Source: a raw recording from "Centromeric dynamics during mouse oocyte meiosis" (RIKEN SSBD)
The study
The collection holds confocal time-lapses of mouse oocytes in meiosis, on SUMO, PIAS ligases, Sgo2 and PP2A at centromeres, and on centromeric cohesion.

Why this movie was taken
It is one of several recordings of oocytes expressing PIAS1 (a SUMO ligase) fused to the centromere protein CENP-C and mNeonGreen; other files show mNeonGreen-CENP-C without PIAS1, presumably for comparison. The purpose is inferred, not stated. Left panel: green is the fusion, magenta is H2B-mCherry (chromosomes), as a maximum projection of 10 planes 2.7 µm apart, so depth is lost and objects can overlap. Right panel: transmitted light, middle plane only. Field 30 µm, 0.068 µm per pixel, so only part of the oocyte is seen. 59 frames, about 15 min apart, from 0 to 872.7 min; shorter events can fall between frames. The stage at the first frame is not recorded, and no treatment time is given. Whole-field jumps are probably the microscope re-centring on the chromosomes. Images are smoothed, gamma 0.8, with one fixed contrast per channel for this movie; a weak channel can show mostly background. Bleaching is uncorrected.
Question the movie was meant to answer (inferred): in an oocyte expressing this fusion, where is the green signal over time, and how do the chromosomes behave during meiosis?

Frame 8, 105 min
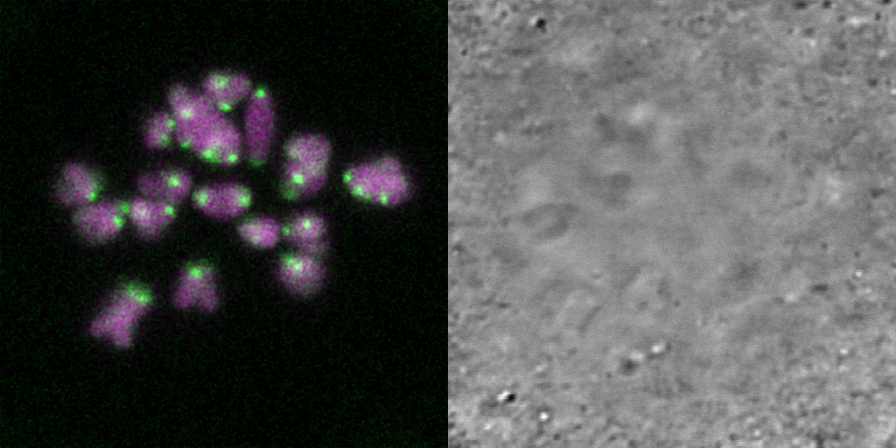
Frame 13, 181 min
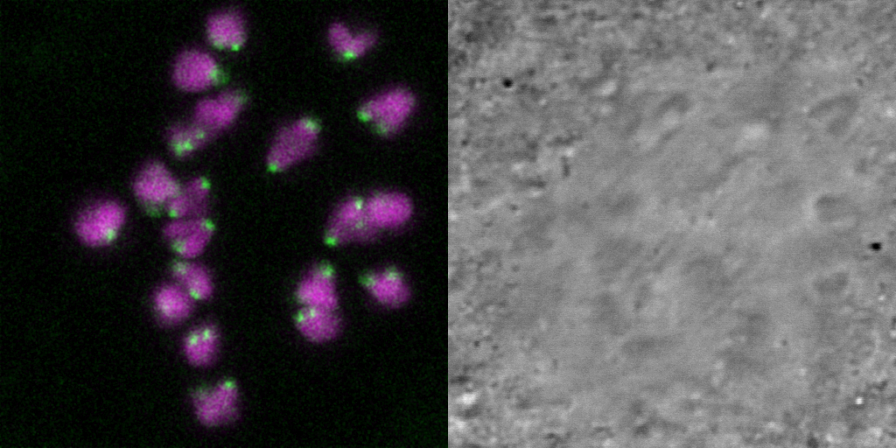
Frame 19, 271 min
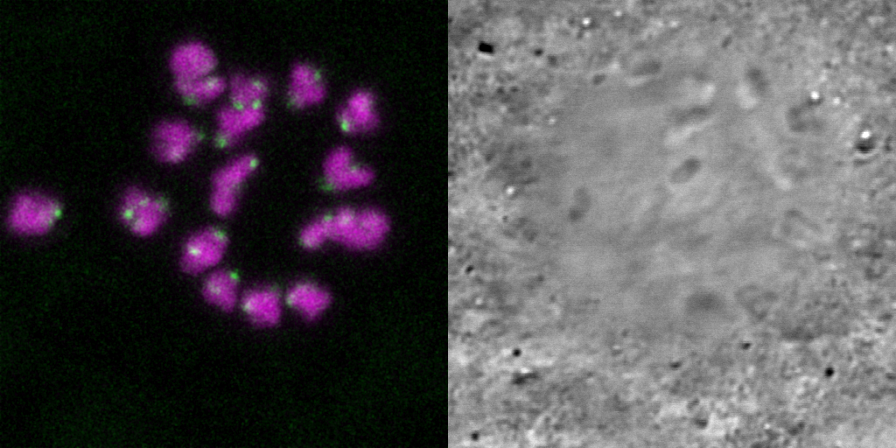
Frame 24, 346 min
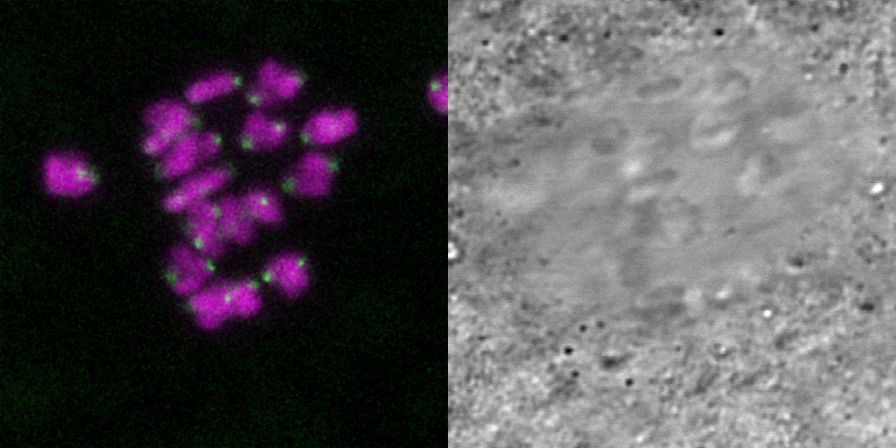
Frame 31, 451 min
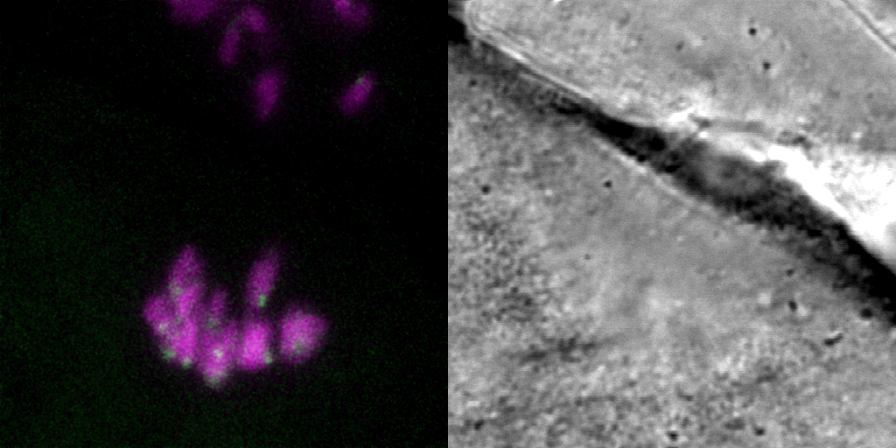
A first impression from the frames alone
Centromeric fusion fades strongly while H2B stays bright, then levels off. Seen: crisp fusion foci at 105-211 min become weak by anaphase I and are only faint from about 512 min to the end, while H2B stays strong. My earlier measurements put the foci at about a quarter of their prometaphase contrast by 512 min, with little change after about 540 min. Continuous bleaching alone would not predict that levelling. Companion movies, as recorded in my summary, showed similar loss in two other fusion oocytes and much less in two mNeonGreen-CENP-C oocytes, starting before anaphase. Known: in human cells, loss of the SUMO protease SENP6 strips centromere proteins (PMC6981222). Inference: PIAS1 at the centromere may promote removal of its own anchor. Exhaustion of the expressed fusion, or different expression levels, are simpler alternatives.

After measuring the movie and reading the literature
A centromere-tethered SUMO ligase fades from mouse oocyte centromeres
In four of four mouse oocytes, a SUMO-adding enzyme fused to a centromere protein faded from centromeres before the first division, while the centromere protein alone stayed nearly steady over that period in two of two oocytes; the cause is untested.

The tests that would settle the cause could not be run: there is no ligase-dead fusion, no matched expression or light dose, no view of endogenous CENP-C or CENP-A, and neither CENP-C-alone oocyte reaches anaphase. What follows is a difference seen in six oocytes from one session.

PIAS1-CENP-C fades from the centromeres in 4 of 4 mouse oocytes while they are still in meiosis I. By frames 24-27, 52-57% of early prometaphase contrast remains in the fusion oocytes, against 101% and 88% in 2 of 2 oocytes with CENP-C alone. The fusion is lost at 0.14-0.18 per hour and CENP-C at about zero, although one control has a wide interval that overlaps three of the fusion oocytes. Aligning the oocytes to nuclear envelope breakdown, and using 5, 10 or 20 foci, keeps the split: 0.11-0.19 against -0.03 to 0.01 per hour. By the end the fusion foci are at 3-14%, but after frame 30 chromatin often reaches the field edge in all four fusion oocytes and never in the controls, so late figures are less secure.

Some measurements go against a simple story. Control L14 also drops to about half late, then partly recovers. Total green on chromatin, arms included, falls in L14 as in the fusion oocytes (0.38 against 0.29-0.37); the difference lies in the foci. The levelling off is seen in 1 of 4 oocytes, and extending that oocyte's early decline predicts 74 units where 54 are seen, so the plateau does not argue against bleaching; the controls do. A steeper stretch around anaphase has no dividing control, and depth contributes: H2B dims in the main oocyte at frames 35-38. Maximum projection of planes 2.7 µm apart could produce part of that step, but hardly the earlier decline.

CENP-C is immobile in mitotic chicken cells through CENP-A binding (PMC8942963); the fusion may bind less firmly. PIAS1 is also a target of RNF4 in human cells (PMC5703878). Removal of the anchor by the ligase itself would resemble the loss of inner centromere proteins without SENP6, the nearest known result (PMC6981222). These are inferences, and the last is the least likely, since chromosomes still congress and separate.

What may be new is the live kinetics of this fusion's loss in oocytes. The record has no paper text, and the probable source, Ding et al. 2018, was not available. If the fusion was used to hold SUMO ligase at centromeres after anaphase, little seems to have remained there by then.

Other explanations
1. Photobleaching alone (about 15%). For: uncorrected, monotonic. Against: same tag and frame interval, yet foci of L20 and L14 are near flat before anaphase. Light dose per oocyte unknown.

2. Catalytic self-removal (about 15%, untested). For: SENP6 loss hyper-SUMOylates CENP-C and CENP-I and strips the inner centromere in human cells (PMC6981222); p97 extraction (review PMC10172491). Against: only the fusion is visible, and chromosomes still congress and separate, so kinetochores are not grossly lost.

3. Degradation of the fusion. For: PIAS1 is an RNF4 substrate. Against: the authors report only a small targeted fraction. Not separable here from weak anchoring.

4. Exhaustion of expressed fusion or different expression. Cannot be tested with per-movie contrast.

5. Stage. All four fusion oocytes divide, neither control reaches anaphase. Explains nothing before anaphase, but could explain the steep phase and all late differences.

6. Projection, depth and field. H2B dips at L6 frames 35-38, L14 foci dip at about frame 34, planes are 2.7 µm apart, late chromatin leaves the field. Could produce part of the step and the late values; unlikely for the earlier decline, when edge contact is rare (0-8 of 19 frames) and controls are imaged identically.

7. Splitting of sister centromeres: at most twofold, after anaphase.

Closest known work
Nearest opened: PMC6981222. Same: excess SUMOylation at centromeres accompanies loss of CENP-C and other inner centromere proteins. Differs: human cycling cells, protease depletion, endogenous proteins. Left as new: the live kinetics of a PIAS1-CENP-C fusion leaving mouse oocyte centromeres, 4 of 4 against 2 of 2.

PMC10172491 (opened): review, polySUMO and p97 remove inner centromere proteins; no such experiment in the passages read.

PMC5703878 (opened): PIAS1 targeted by RNF4 in U2OS; no centromere, no oocyte.

PMC8942963 (opened): CENP-C immobile in mitotic DT40 cells, mutants mobile; no PIAS1.

PMC9194678 (opened): SUMO in mouse oocytes; no PIAS1-CENP-C.

PMC6726658 (abstract only): SENP6 and CCAN.

Ding et al. 2018: probable source, not available.

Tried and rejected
Plateau as evidence against bleaching: rejected (1 of 4; an unbroken exponential ends near the L6 value).

Raw contrast without noise floor: rejected; the floor is about a third of late L6 signal and about half of the others'.

'Non-overlapping rates' between constructs, in my first draft: withdrawn; L14's interval overlaps three fusion intervals.

Total chromatin green as a measure of construct difference: does not separate L14 from the fusion oocytes, because arm signal fades in both constructs (arm rates 0.31-0.57 per h fusion, 0.30 and 0.72 controls).

Cytoplasmic green as a test of release versus degradation: not interpretable; it rises late in L6 and L4 but also in control L14, and the field moves.

A check gave no output and was replaced by a check. Checks were refused (search limit), so CENP-C levels between metaphase I and II and centromere-tethered PIAS were not searched further.

